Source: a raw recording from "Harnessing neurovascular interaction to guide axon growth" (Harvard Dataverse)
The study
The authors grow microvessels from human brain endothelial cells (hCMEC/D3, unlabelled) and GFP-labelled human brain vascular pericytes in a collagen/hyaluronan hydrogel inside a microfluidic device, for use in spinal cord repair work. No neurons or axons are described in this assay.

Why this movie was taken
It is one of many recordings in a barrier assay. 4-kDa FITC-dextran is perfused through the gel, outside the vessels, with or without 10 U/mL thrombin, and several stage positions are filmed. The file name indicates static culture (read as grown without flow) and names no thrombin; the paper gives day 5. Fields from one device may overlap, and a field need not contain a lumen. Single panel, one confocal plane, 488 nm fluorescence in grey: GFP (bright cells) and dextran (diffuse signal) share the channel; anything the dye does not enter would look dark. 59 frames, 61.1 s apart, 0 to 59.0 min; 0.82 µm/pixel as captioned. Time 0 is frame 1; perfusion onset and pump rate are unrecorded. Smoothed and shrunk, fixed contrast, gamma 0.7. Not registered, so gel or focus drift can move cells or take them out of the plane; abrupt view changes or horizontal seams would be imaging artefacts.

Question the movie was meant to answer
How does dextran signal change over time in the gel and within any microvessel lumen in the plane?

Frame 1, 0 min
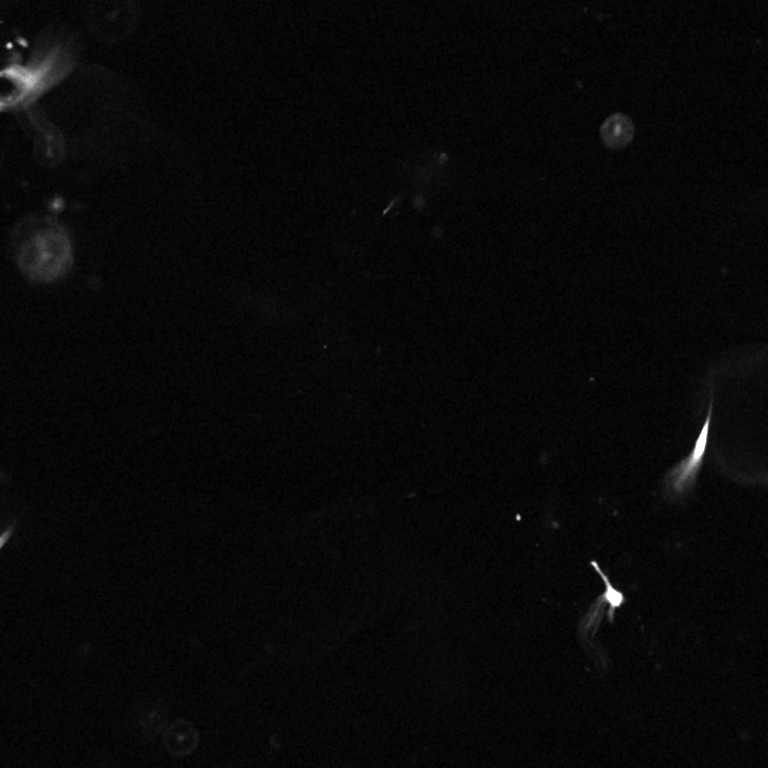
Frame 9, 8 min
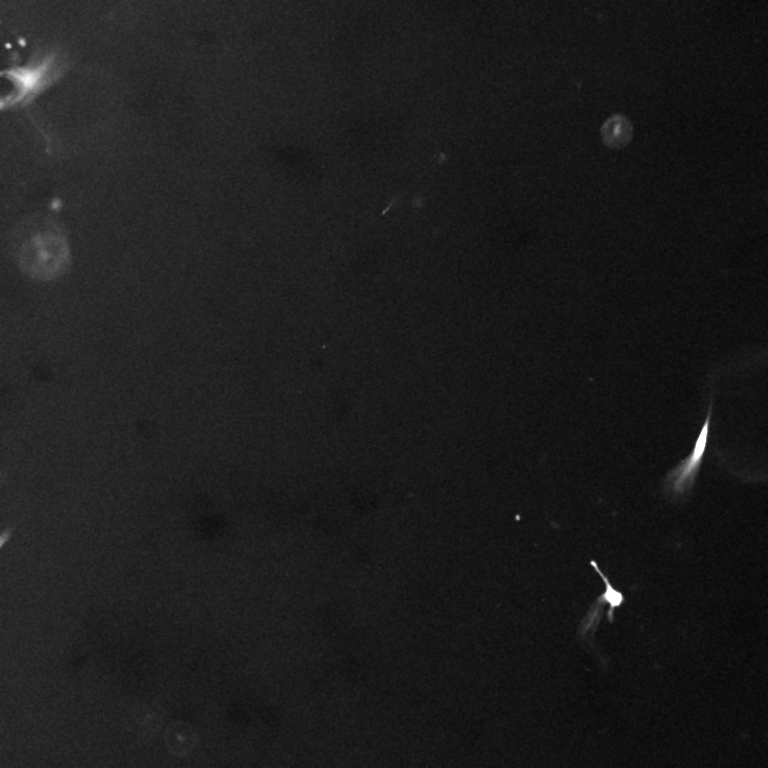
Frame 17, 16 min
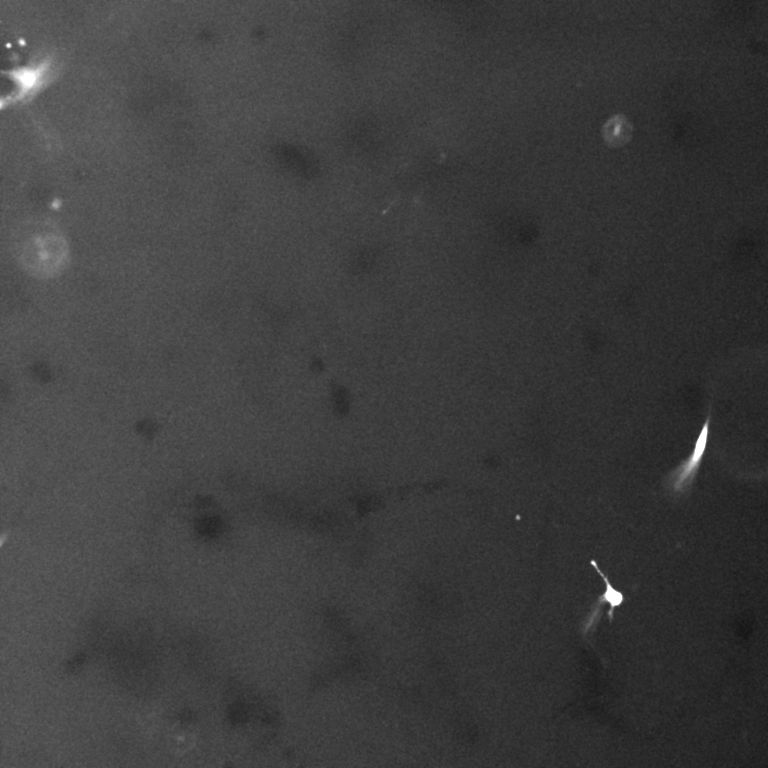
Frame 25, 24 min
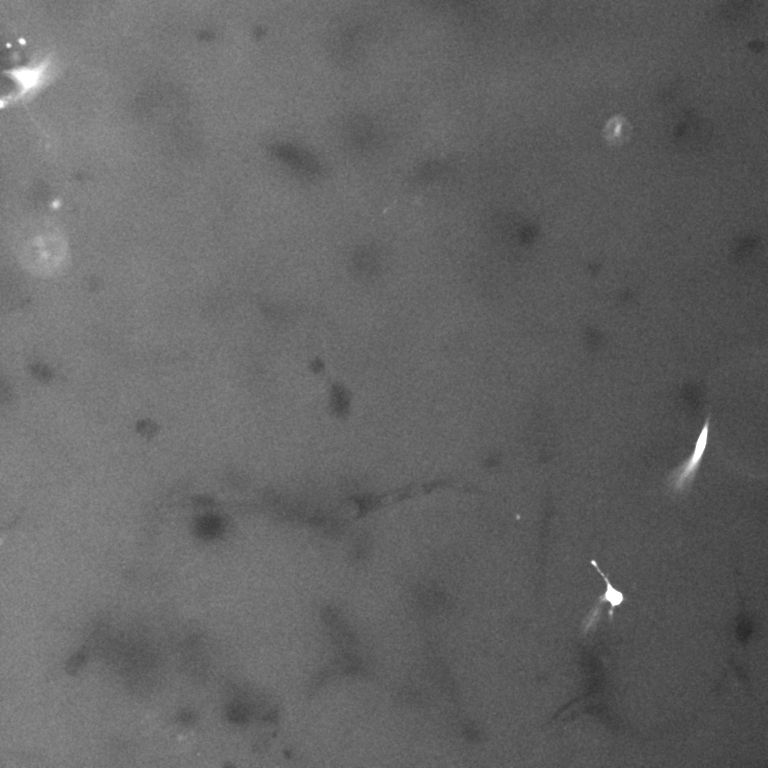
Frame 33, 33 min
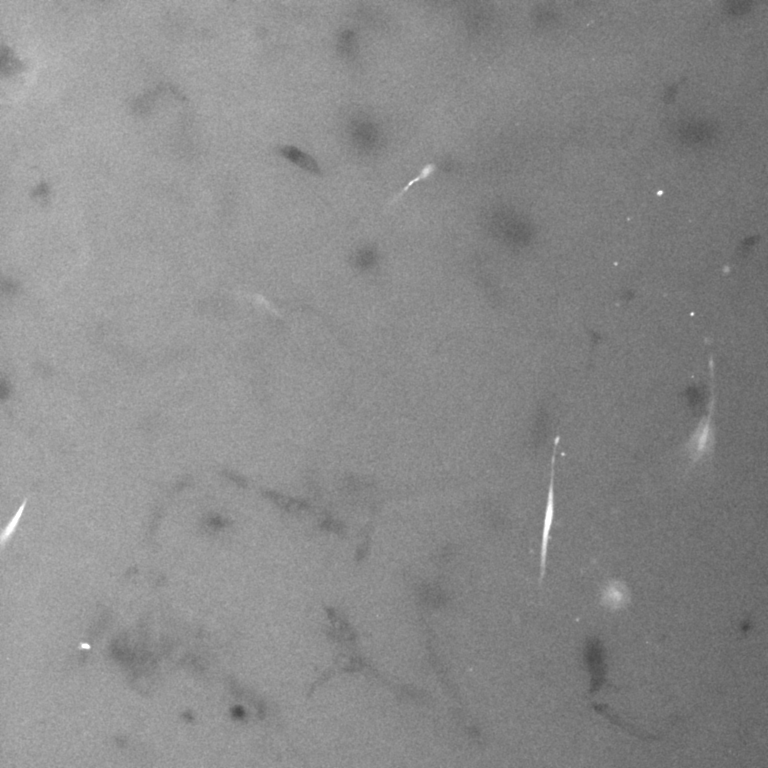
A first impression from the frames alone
GFP pericytes appear to switch from faintly bright to dark as dextran fills the gel, so some dark 'unlabelled' cells may be pericytes. Seen: before the dye arrives, a very faint vertical haze lies where the long pericyte will later appear. From about 18 to 26 min the same place shows a dark streak, and after the plane jump a bright GFP cell occupies it. In the upper middle, a faint GFP streak with haze at 0 min gives way to a dark patch at about 23-26 min, where a bright pericyte body appears later. Inference: a defocused GFP cell adds little light but still displaces dextran, so its contrast should fall to zero and then reverse once the gel outshines it. This is simpler than two cells overlapping twice by chance. It would weaken the rule that dark means endothelial. It could also explain why thin pericyte processes vanish later without retracting. The early haze is close to background, so confidence is moderate.

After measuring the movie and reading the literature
Faint pericyte sites turn dark as dye arrives
At four places where a green pericyte later came into focus, a faint glow turned into a dark patch as green dye filled the gel, but the cell simply displacing dye is too weak to explain it and the cause could not be settled from one plane and one colour.

No z-stack or second dye colour exists here, so the cause is untested; the reversal itself is measured.

Green pericytes and green dextran share one channel. A cell can be bright by its GFP or dark by excluding dye. The first reader saw two places glow faintly, darken as dye arrived, then hold a bright pericyte after a focus jump. The pixels confirm this and add two: 4 of 4 cells newly in focus in this field behaved so. The long spindle went from +0.97 to -4.54 against local gel, the upper-middle cell from +2.47 to -11.87. Contrast falls in line with gel dye (r2 0.978-0.994). Early glow beats random placement at all four. Darkness does so individually at two, with combined p = 0.002. The jump moved the image only 2.4 px sideways. A punctum fades before the jump, so some bleaching or focus creep is present.

In field13, 3 of 3 candidates flip but only one is darker than chance, and there time fits about as well as dye. Field17 already held dye. In dev3_field13, five sites without early glow were not dark.

The reader's cause does not fit. If one cell both glows and displaces dye, defocus weakens both equally and the flip should come when dye matches the cell's true brightness. Cells in this field read at least 236 in focus, yet three sites flip at 10-13 and one at 52. The model predicts the wrong sign at 7 of 7 sites. This is inference from linear imaging.

Two causes remain and neither is established. The pericyte may shade the plane optically. The spindle, whose glow, streak and cell share a line, suits that. But among 10 GFP cells that lost focus in three movies only 2 were dark, none of them in field14. Or an unlabelled cell may lie against the pericyte, as where one glowing tail overlies a body that stays dark. But 0 of 10 in-focus GFP cells had excess dark material around them, although a partner above or below would be missed.

The warning that some dark cells may be pericytes holds weakly: 8 of 62 dark objects had early glow and 4 became GFP. A frame before dye entry would flag them.

The source passages read do not discuss this. A review already states that labelled cells and dye can share a colour if the cells are brighter. This is a new instance of known optics: a caution for one-colour barrier assays, not new biology.

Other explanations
1. One defocused GFP cell displacing dye (reader). For: linear flip with dye. Against: flip level 5 to 22 times too low, wrong sign predicted at 7 of 7 sites. About 5%.

2. Optical shadow of the same pericyte. For: the co-aligned spindle streak. Against: in the reverse test, GFP cells bright before a jump and no longer bright after it should turn dark. Of 10 such cells in field14, field13 and dev3, only 2 were dark at p below 0.05 (both dev3, p 0.029); in field14 it was 0 of 3, all rounded, and field13 0 of 1. The two dev3 cells had dark material beside them before the jump. About 40%.

3. Pericyte against an unlabelled cell. For: mixed pericyte-endothelial structures in this culture; the glowing tail of the lower bright cell lies over a body that stays dark. Against: 0 of 10 in-focus GFP cells had more dark material in a surrounding ring than chance; upper middle p 0.197, upper left p 0.267, spindle p 1.0. A neighbour above or below would be missed. About 40%.

4. Focus creep or bleaching. For: fading punctum, later brightening; in field13 time fits as well as dye (r2 0.945-0.970 against 0.959-0.974; 0.873 against 0.871). Against: dye fits better than time at 4 of 4 field14 sites. Contributory; as sole cause about 10%.

5. Chance. Combined p 0.0006 over 7 sites, but only 3 of 7 individually below 0.05. About 3%.

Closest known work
Nearest: PMC10902105 (opened), review of shadow imaging. Same: labelled cells and extracellular dye can share one colour and be separated by intensity if cells are brighter than dye. Differs, and left as new: faint GFP sites going from bright to dark during dye inflow, at dye levels below the cells' in-focus brightness.

PMC10570379 (opened): confocal shadow imaging, GFP microglia with a red dye. Same dark contrast; separate colours.

PMC8341626 (opened): extracellular dextran outlines dark cells as it arrives; actin-GFP cells with rhodamine-dextran. Separate colours; no flip in passages read.

PMC6168557 (abstract only): attenuation shadows in light-sheet microscopy; different microscope.

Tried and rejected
Lateral shift at the jump: 2.4 px, rejected. Noise: rejected for the glow. Display gamma: alternatives tried for one site only. Averaging, smoothing and excerpting: the flip is in single frames, and all 27 pre-jump frames were used. The one-plane projection of depth is not excluded; it is the core of both remaining causes. Background subtraction could bias faint signals near bright cells, but contrasts used local rings. Puncta as a displacement control: inconclusive (slope -1.66). Field17 in the reverse test: uninformative, because its threshold also picked up bright dye regions (inference). Searches for a published reversal found none.

